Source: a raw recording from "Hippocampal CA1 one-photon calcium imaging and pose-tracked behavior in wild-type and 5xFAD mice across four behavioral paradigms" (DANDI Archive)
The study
Mice explored open fields or did a contextual fear task while dorsal CA1 was imaged through a GRIN lens with a head-mounted miniscope. The collection is for asking how CA1 cells represent place, movement, objects and context across days, genotypes and treatments.

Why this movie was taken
It is one of 201 sessions, not chosen for its content. A wild-type male, 11 months old, moves freely in a round 98 cm arena on day 3 of 3, one day after MK-801 (NMDA-receptor blocker, 0.3 mg/kg); no injection today. GCaMP6s brightens as calcium rises. Left: fluorescence, fixed contrast. Right: local dF/F above each pixel's 30th percentile, diffuse background removed, black 0 to white +24.1%; field-wide changes show only on the left. 178 frames over 59.43 s, about 0.34 s apart, each averaging 10 raw frames, so brief events are blurred; 2.47 µm per pixel. The clip starts 641 s into the session. Motion-corrected by the authors; lossy compression leaves blocky texture. Scored behaviour: by the wall throughout; rearing 33.3-33.9 and 38.7-39.7 s; mean speed 5-10 cm/s at 0-4 and 28-32 s, 5 at 34-36 s, otherwise 0-4.

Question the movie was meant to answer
Which CA1 cells change in calcium, when, and is this related to the animal's movement or rearing?

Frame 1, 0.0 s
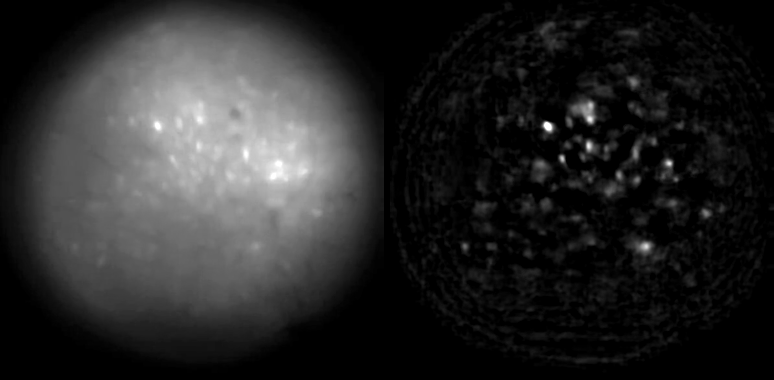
Pyramidal neurons of dorsal CA1 lie packed in a thin layer beneath the lens and combine input from CA3 and entorhinal cortex, under the control of local interneurons. In other recordings, many of these cells fire in bursts at particular places, mostly during running, while pauses favour brief synchronous reactivation during sharp-wave ripples. Each burst lets calcium in through voltage-gated channels; GCaMP6s then brightens and fades over a second or more, so it reports recent firing rather than single spikes. The indicator is driven here by the general CAG promoter, which in cortex labels mostly neurons and a few astrocytes [PMC12536318], so most of these cells are probably pyramidal but some could be interneurons or glia. The recording asks whether these calcium rises follow walking, pausing or rearing along the wall. Yesterday's MK-801 has probably largely cleared, though lasting effects on plasticity cannot be judged here.

The mouse is walking at about 5 cm/s, and only a small fraction of the population is strongly active. One soma-sized spot is well above its own baseline, with a close pair and several weaker cells scattered around it and another lone cell farther off. Some cells bright in raw fluorescence, including the brightest cluster, show little dF/F, so their brightness probably reflects resting calcium, indicator level or focus. Hazy patches around the sharp spots are probably out-of-focus cells or neuropil. One frame cannot tell whether these cells are rising or decaying, or tie them to locomotion.

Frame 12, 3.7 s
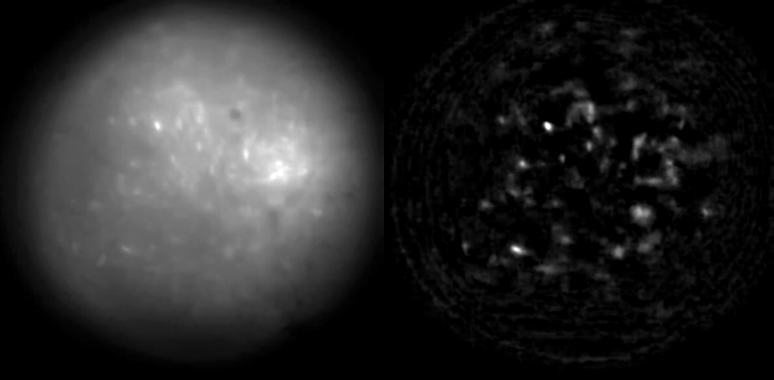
Activity passes from one small set of CA1 cells to another while the mouse keeps walking. The lone cell that was bright at the start was already decaying, and it loses about half its signal over 3 s as GCaMP6s signal falls. A previously quiet, elongated cell on the opposite side of the field switches on between 1.3 and 2.0 s, peaks near 2.4 s, then dims. That fast rise and slower fall fits a short burst of spikes opening voltage-gated calcium channels, followed by calcium clearance and slow indicator decay.

Cells bordering the brightest raw cluster also rise from about 1.3 s, and a broader, softer source appears by 3.0 s, probably a cell out of focus. The brightest soma stays elevated throughout, suggesting continued firing or overlapping bursts.

Mean speed doubles from about 5 to 10 cm/s near 2 s, so the later of these onsets could follow the faster walk, but the earlier ones come before it and the lone cell only declines. Staggered timing therefore fits one shared speed signal poorly without excluding a contribution. Place-related firing could produce it, but without position or repeated passes that remains a guess.

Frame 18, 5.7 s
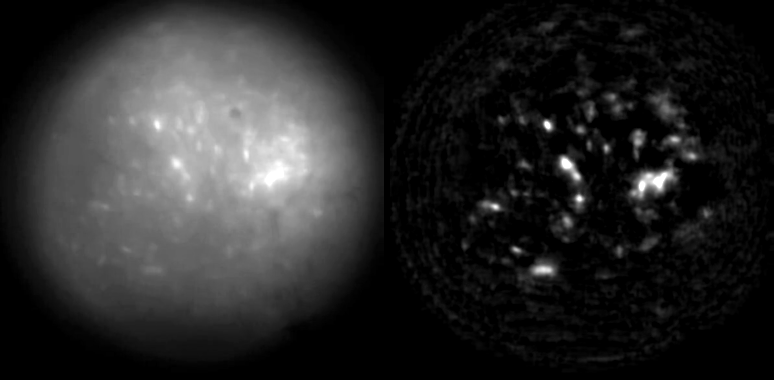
Several separate groups of CA1 cells become active almost together about a second after the mouse slows, unlike the staggered turnover during walking. Mean speed falls below 5 cm/s at about 4 s, and until 5.0 s most of the population changes little while the elongated cell keeps fading. The exception is a broad source near that cell, which has been rising slowly since about 3 s, before the slowing, and then climbs faster with the rest. By 5.4 s, an elongated source in mid-field, a small spot at its end and the cells bordering the brightest raw cluster have switched on; most brighten further by 5.7 s, when another cell joins at the side and two cells above begin to rise.

The raw fluorescence also brightens at the main sites, and the long-active soma stays put, so real calcium entry is likelier than a tissue shift. Shared excitatory drive probably recruited these cells. Sharp-wave ripple reactivation is possible at low speed, but without electrical recording, and with 0.34 s averaging, it cannot be separated from coincident place-related bursts; in other CA1 recordings synchronous groups form in both walking and immobility and need not follow ripples [PMC12517686]. One slowing episode also cannot establish a link to movement.

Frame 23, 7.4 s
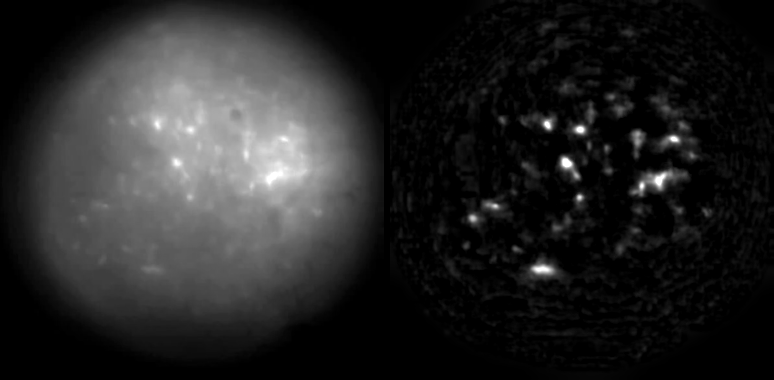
The group that switched on together begins to split up, some members winding down while others go on rising. The small spot below the mid-field source dims from about 6.0 s, as does the mid-field side of the cells bordering the brightest raw cluster, as expected when firing drops and GCaMP6s signal decays over a second or more; the neighbouring part of that cluster border stays strong. The upper end of the elongated mid-field source keeps brightening in raw fluorescence until about 7.1 s while its lower end fades, so this is probably a cell body plus a neighbour or process rather than one uniform cell. The broad, elongated lower source still gains signal, suggesting further spikes.

An upper mid-field cell and another at the cluster's upper edge, both already rising at 5.7 s, are strong by 6.0-6.4 s and stay bright, so they joined within a few hundred milliseconds of the main group. Only a cell on the opposite side strengthens gradually, up to 7.4 s. The original recruitment was therefore fairly compact, and a brief common input remains possible for its start. It would not explain the different durations that follow, which suggest cells differ in how long they keep spiking. Speed remains below 5 cm/s throughout.

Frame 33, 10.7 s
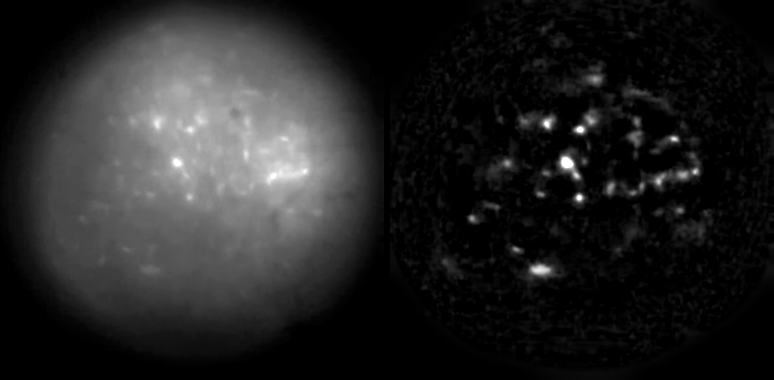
CA1 now reactivates part of the group from 5.4 s while other members stay on their decay. The mid-field source dims slightly until 9.1 s, then rebrightens by 9.4-9.7 s together with its lower extension and the small spot below, also in raw fluorescence, so these cells probably fired a second round of bursts. The lower extension recovering with the soma makes a process of the same cell somewhat likelier than before, though a co-active neighbour still fits. The cells bordering the brightest raw cluster mostly keep fading, so the original group did not return as a unit; only a subset may share input.

Other cells join separately: a soft source beside the upper mid-field cell by 8.4 s, two small cells by 9.1 s, one between mid-field and the cluster by 9.7 s, and a spot at the cluster's outer edge by 10.4-10.7 s. One of the two small cells is the elongated cell from 2.4 s firing again. Several fade within about a second. The broad lower source persists too long for one burst, suggesting continued spiking. With speed still below 5 cm/s, this turnover does not need faster walking.

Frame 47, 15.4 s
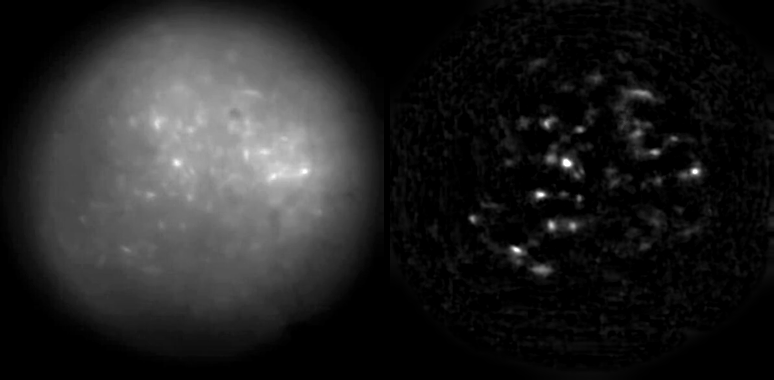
CA1 changes its active set while the mouse stays below 5 cm/s, and much of the change is cells firing again rather than new cells joining. The broad lower source, sustained since about 5 s, finally decays from about 11.4 s, suggesting its prolonged firing has dropped. Its small elongated neighbour, already active at 2.4 and 9.1 s, rises again by 12.4 s and peaks near 13.1 s, so adjacent cells run on separate schedules, which a tissue shift or field-wide signal would not explain.

The cell beside the small mid-field spot, seen at 9.1 s, strengthens between 12.4 and 13.8 s and holds, and the cell at the cluster's outer edge makes a second upward step at 14.1-14.4 s. A cell in the upper cluster peaks near 13.8 s. The clearest newcomers are two neighbouring cells below mid-field that emerge together by 14.8 s, perhaps through shared input. Mean speed is close to zero from 14 s, so these last onsets hardly need a change of place, though posture and head direction are unknown.

The mid-field soma stays bright, in raw fluorescence too, while its lower extension fades with the small spot, so the extension is less clearly a process of that cell than I suggested.

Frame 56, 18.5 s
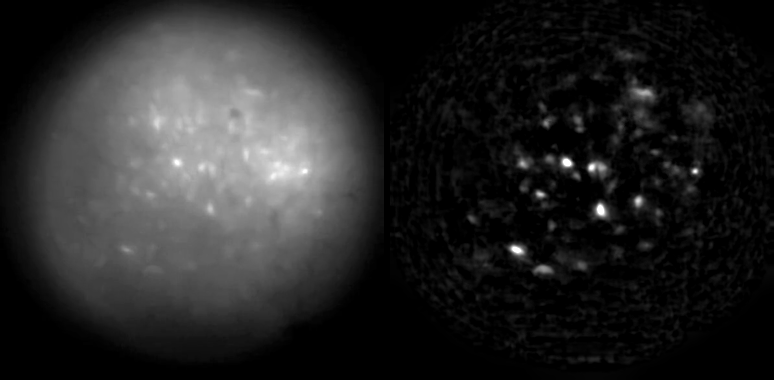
CA1 recruits another small group within about a second, while the mouse still moves below 5 cm/s and earlier cells wind down. A previously quiet cell below and beside the mid-field soma switches on by 17.5 s and is strongly bright by 18.1 s. A close pair next to that soma then appears by 18.1 s, and another cell toward the bright cluster strengthens by 18.5 s. All are small, fixed sources, and the first cell and the pair also brighten in raw fluorescence, so they probably reflect new spike bursts. The spread of onsets fits sequential drive better than one brief ripple, though averaging limits the timing.

The mid-field soma and its lower extension brighten together at 16.5-16.8 s and then decline, restoring some support for one cell with its process; a co-active neighbour still fits. A compact cell low in the field dims until 16.8 s, then rebrightens by 17.5 s, suggesting renewed firing. The two neighbours that emerged together at 14.8 s also fade together, consistent with shared input.

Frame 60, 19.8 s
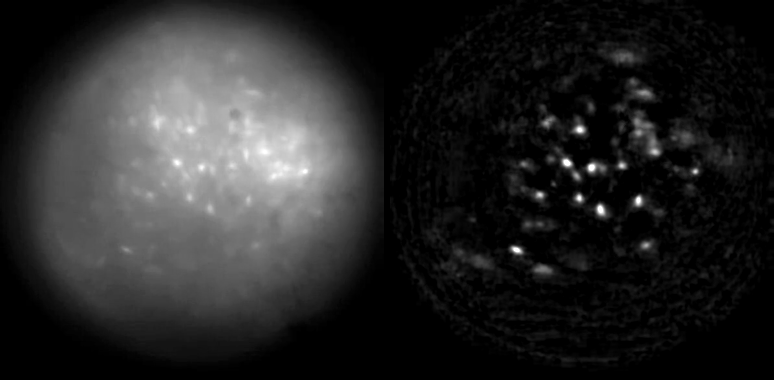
CA1 keeps recruiting cells in steps of a few hundred milliseconds while the mouse stays below 5 cm/s, and several of them have fired before in this minute. A cell beside the close pair and the lone cell that was bright at the start, low on the cluster side, emerge by 18.8 s and are clearly active by 19.1 s; the lone cell is already dimming by 19.8 s, fitting a short burst. The small mid-field spot that fired at 5.4 and 9.4 s switches on again by 19.5 s, and the upper mid-field cell first recruited near 5.7 s rises sharply to 19.8 s, both also in raw fluorescence. A broad patch along the brightest cluster then brightens, probably several overlapping or out-of-focus cells plus neuropil.

Within the close pair, one member strengthens while the other fades, so any shared drive did not keep them together. The mid-field soma's lower extension rebrightens at 19.8 s along with the small spot while the soma itself declines in raw fluorescence, favouring a separate neighbour over a process of that soma. Activity is becoming more widespread without a change in speed band, so small shifts in posture or place, or internally generated sequences, remain possible drivers; repeat firing by the same cells does not choose between them.

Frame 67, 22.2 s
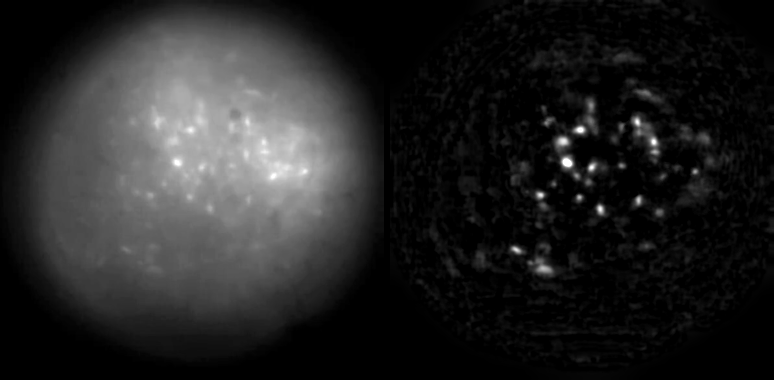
CA1 shifts its strongest activity to a few neighbouring cells while several members of the 17-20 s group wind down, with the mouse still below 5 cm/s. Along the brightest cluster, the broad patch resolves by 20.5 s into several compact sources that stay active, supporting overlapping cells there. Haze beyond the cluster fades from about 20.8 s, probably as out-of-focus cells or neuropil quieten.

A cell between the mid-field soma and the upper mid-field cell emerges softly by 20.5 s and is strongly bright by 21.5 s. The mid-field soma then rises sharply to 22.2 s, also in raw fluorescence, probably reflecting a renewed burst. Its lower extension fades during that rise, which now favours a separate neighbour more clearly, though a process with different calcium dynamics cannot be excluded.

The low cluster-side cell and those recruited near mid-field dim gradually, fitting reduced firing and slow indicator decay. This local handover again occurs without a change in speed band.

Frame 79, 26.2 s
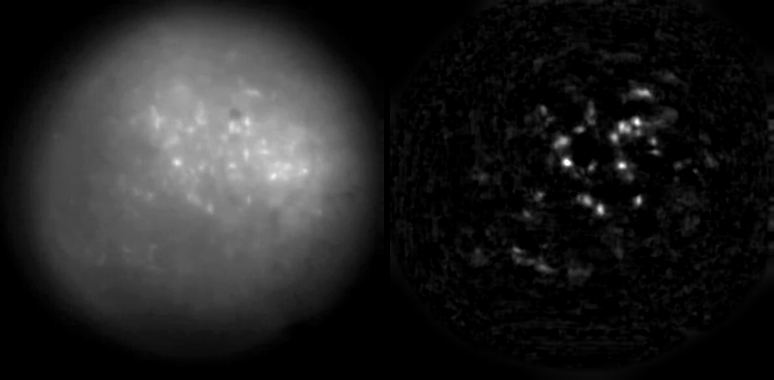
CA1 activity moves from the mid-field group to cells at the near edge of the bright cluster, while the mouse still travels below 5 cm/s. The cell at the cluster's upper edge strengthens by 23.5 s. A neighbour joins by 24.2 s and another by 25.5 s, and these also stand out in raw fluorescence by 26.2 s, so local spike bursts are likelier than a background change. Their stepwise onsets over about 2 s fit sequential recruitment better than one brief ripple.

A cell between mid-field and the cluster rises from 24.2 s to strong activity by 25.5 s, while one below it rebrightens to about 24.8 s and then declines, suggesting a separate renewed burst. The mid-field soma fades only slowly, whereas the cells just above it and the low pair far from the cluster dim more clearly, fitting reduced firing plus slow GCaMP6s decay. Curved haze around the cluster probably comes from out-of-focus cells or neuropil. Position-related drive remains possible but untested.

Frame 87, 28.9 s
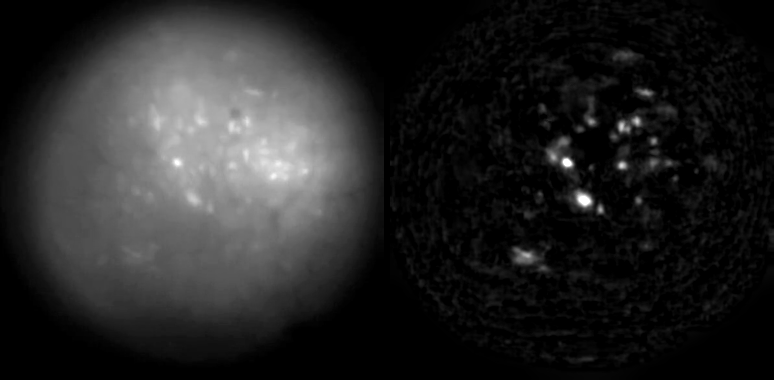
CA1 shifts its strongest activity away from the bright cluster's near edge to a few cells on the far side of mid-field, and this shift starts before the mouse speeds up. The bright mid-field soma strengthens by 27.2-27.5 s and stays high, while a cell below it, one of a touching pair, rises at 26.5-27.2 s and is stronger and broader by 28.9 s. Both also brighten in raw fluorescence, so renewed spike bursts are likely. The pair's other member dims, so the two do not follow one drive.

A broad source low in the field rises from about 27.2 s, peaks near 27.9 s and partly decays, a short episode probably from overlapping or out-of-focus cells. Cells at the cluster's near edge fade gradually.

Mean speed returns to 5-10 cm/s at about 28 s. The pair member's further rise and a soft source emerging beside the mid-field soma by 28.5-28.9 s follow that change, but the earlier onsets do not. Anticipation or place-related firing is possible, and one transition cannot decide.

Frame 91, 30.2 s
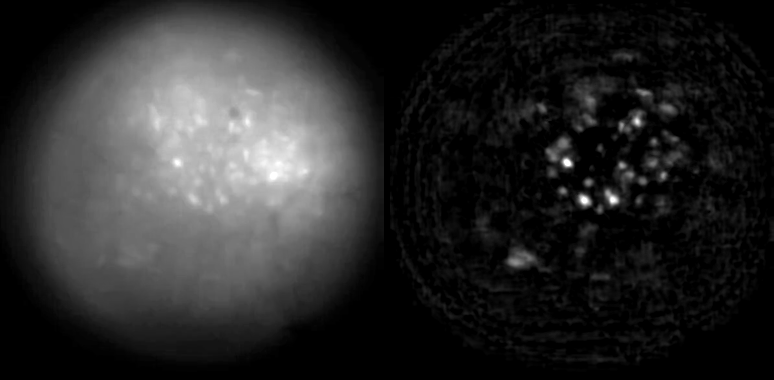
CA1 recruits many more cells as the walk quickens, while the strongest cell of the previous interval winds down. Near the cluster's edge, one cell appears by 29.5 s and a neighbour by 29.9 s. Across from the bright pair member, a quiet spot switches on by 29.9 s and is strong, with a small adjoining lobe, by 30.2 s. At 30.2 s several small cells near the pair and the mid-field soma also appear together. The strong newcomer and the bright cluster brighten in raw fluorescence too, so new spike bursts are likely.

The whole raw field brightens at the same time, by about 16% between 28.2 and 30.2 s, mostly in the last two-thirds of a second, as mean speed goes from 1 to 5 and then 10 cm/s. The rise extends beyond the active cells, so neuropil and deeper cells may have become more active with locomotion, but a focus or blood-flow change could also contribute.

The pair member shrinks from 29.5 s, fitting reduced firing and GCaMP6s decay, while the mid-field soma only declines slowly. Locomotor drive or new place input could underlie this joint recruitment. A similar group followed slowing at 5.4 s without such a field-wide rise, so group recruitment alone does not track speed, whereas the diffuse signal here does.

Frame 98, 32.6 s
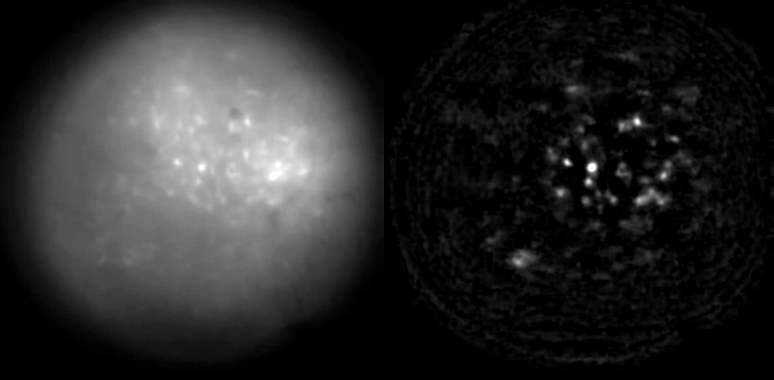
CA1 hands its strongest activity to two adjacent cells about a second apart while the 28-30 s group winds down. The first, above the bright pair member, was faint at 30.2 s, switches on by 30.6 s and then slowly dims. The second, just above it, is the close-pair member last active around 18-22 s; it emerges by 31.6 s and becomes the strongest cell by 32.2-32.6 s, also clear in raw fluorescence, and its climb over several frames suggests repeated spiking. Below the bright cluster, neighbouring cells join from 30.6 s into a row that stays active, some probably overlapping.

The newcomer and its lobe, the pair member and the mid-field soma all decay, as expected when firing drops. These declines, and the second cell's onset, precede the slowing at about 32 s, so slowing did not start this handover. Successive place-related bursts along the wall would fit, but a two-photon study of freely moving mice found no relation between where CA1 place cells sit and where they fire [PMC12933062], so adjacency alone does not show a path.

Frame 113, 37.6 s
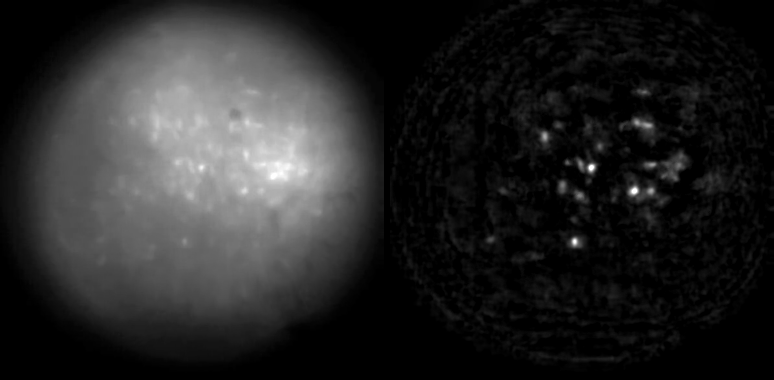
CA1 recruits a new cell in the row below the bright cluster just before the rear, then passes activity to its neighbour after the mouse is back down. The first cell starts rising at 32.2-32.6 s and is already strong at 32.9 s, before the scored rear at 33.3-33.9 s; it then stays high through the rear to about 34.9 s. Its onset sits nearer the slowing at about 32 s, so the rear cannot have triggered it, although preparation for rearing cannot be excluded. The neighbour emerges at 34.2-34.6 s, at about 5 cm/s, and dominates by 35.9 s as the first fades, suggesting separate bursts rather than one shared drive.

The strongest mid-field cell, which began rising during the faster walk, reaches its raw maximum at 33.6-34.2 s and declines from about 34.6 s, so rearing did not start it either. The broad low source decays away by 36.9 s. By then a previously silent, isolated cell is strongly active, also in raw fluorescence, and another cell has appeared at the upper side of mid-field, both from 36.3-36.6 s. These onsets fall near the slowing at 36 s, but similar turnover occurred without speed changes. The growing patch beside the cluster probably reflects out-of-focus cells or neuropil.

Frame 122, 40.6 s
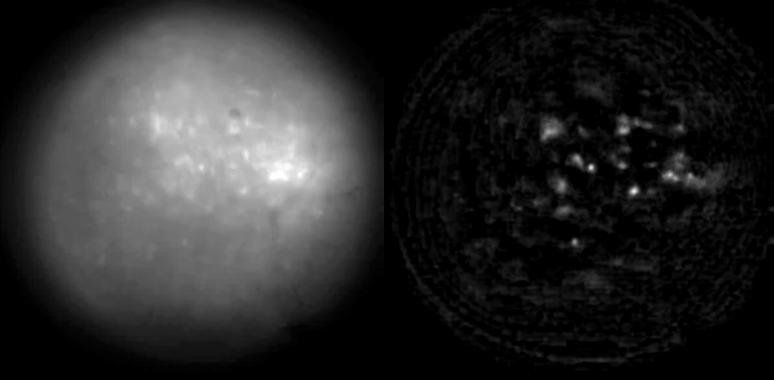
CA1 recruits a broader group of cells during the second rear (38.7-39.7 s), while the previously strongest cells wind down. The lower edge of the bright cluster begins strengthening by 38.6-38.9 s, around rear onset. By 39.6 s a cell between mid-field and the cluster, another at the end of the elongated upper source, and soft sources beside and below the bright mid-field cell have risen. The compact cell at the upper side of mid-field becomes a broad patch that strengthens to 40.3 s, also in raw fluorescence, probably as overlapping or out-of-focus neighbours fire.

Neither bright cell in the row below the cluster rises with this rear: one dims slightly and its weaker neighbour fades. The isolated low cell also decays steadily. No cell yet shows a response to both rears.

Shared input linked to rearing is possible, but growth continues after it ends. The raw field brightens by about 9% between 38.6 and 40.6 s, well outside the active cells too, while mean speed is 3-4 cm/s. Around the first rear the field instead dipped and rose only afterwards, so this is not a consistent rearing signal. Because several newcomers are diffuse, more active neuropil, blood flow or a small focus shift may contribute to them.

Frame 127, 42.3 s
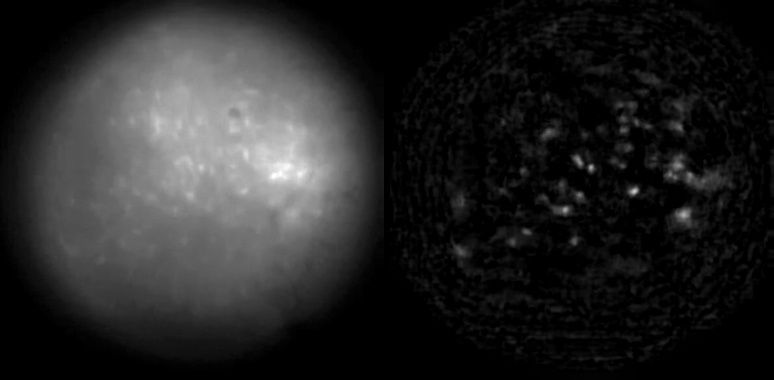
CA1 lets the group recruited around the second rear wind down and brings in scattered cells farther out, with the mouse off its hind legs and below 5 cm/s. The broad patch at the upper side of mid-field shrinks steadily from 41.0 s, and the soft source beneath the bright mid-field cell and the sharp lower edge of the cluster also dim, fitting reduced firing plus slow GCaMP6s decay. The next cell below instead strengthens to about 41.6 s as a small neighbour appears, so they do not share that decline.

Below the cluster, a quiet cell emerges at 41.6 s and is strongly active by 42.3 s, probably a new burst. Several weaker cells toward the opposite edge follow by 42.0-42.3 s. The row's brightest cell barely changes, again showing no tie to rearing.

The raw field, which had brightened through the rear, falls back by about 7% between 41.0 and 42.3 s. A drop in diffuse neuropil or out-of-focus activity could explain part of the patch's loss, and the new cells rise against that falling background, which favours real local calcium entry at the stronger one.

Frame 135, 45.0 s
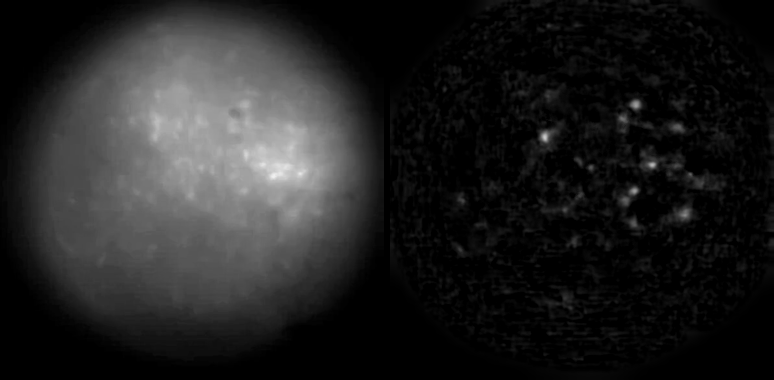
CA1 recruits small, separate sets of cells while the mouse stays below 5 cm/s with no rear, and most of the scattered group from 42.3 s winds down. Between 42.6 and 43.3 s, two neighbours of the brightest cell in the row below the cluster switch on, one touching it and one just beyond. They appear almost together and then dim from about 44 s, so brief shared input is possible. The larger cell below the cluster also fades gradually.

An upper cell strengthens from 43.3 s and peaks around 43.6-44.0 s. By 44.7 s the compact cell at the upper side of mid-field, last bright before the second rear, has risen sharply again, and a cell at the cluster's near edge begins in the same frame and brightens to 45.0 s. Onsets within the interval therefore come in two or three steps over about 2 s, which does not fit one brief ripple.

The mid-field pair and the weaker cells toward the opposite edge fade, fitting reduced firing plus slow GCaMP6s decay. The raw field also dims somewhat, so quieter neuropil or a small focus change may contribute, but neither readily explains selective new onsets.

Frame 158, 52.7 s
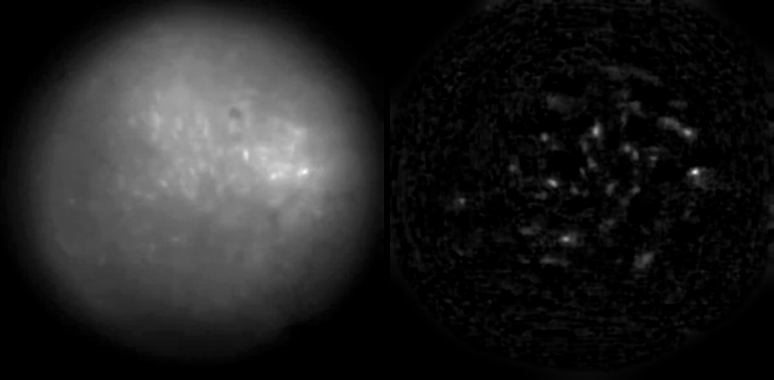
CA1 first lets its active set run down, then recruits a broader mid-field group, all with the mouse below 5 cm/s and not rearing. By 47.7 s the compact cell at the upper side of mid-field and the cells along and below the cluster have dimmed, fitting reduced firing plus GCaMP6s decay, though a cell near the top switches on meanwhile. A mid-field pair appears at 48.3-48.7 s, and by 49.0 s a central cell and another above them have joined. The central cell peaks near 49.5 s and one pair member fades early, while the pair's stronger member climbs to about 50.4 s and the cell above to 51.4 s. Shared excitatory drive is possible, but these durations suggest more than one brief ripple.

Activity then moves to a cell at the cluster's upper side by 51.4 s, and by 52.0-52.7 s to the cell at its outer edge that fired at 10-15 s, strongly bright in raw fluorescence too, and a low cell. A thin curved source at 46.3-47.7 s could be a dendrite or a vessel edge shifting in focus. This rebound again needs neither faster walking nor rearing.

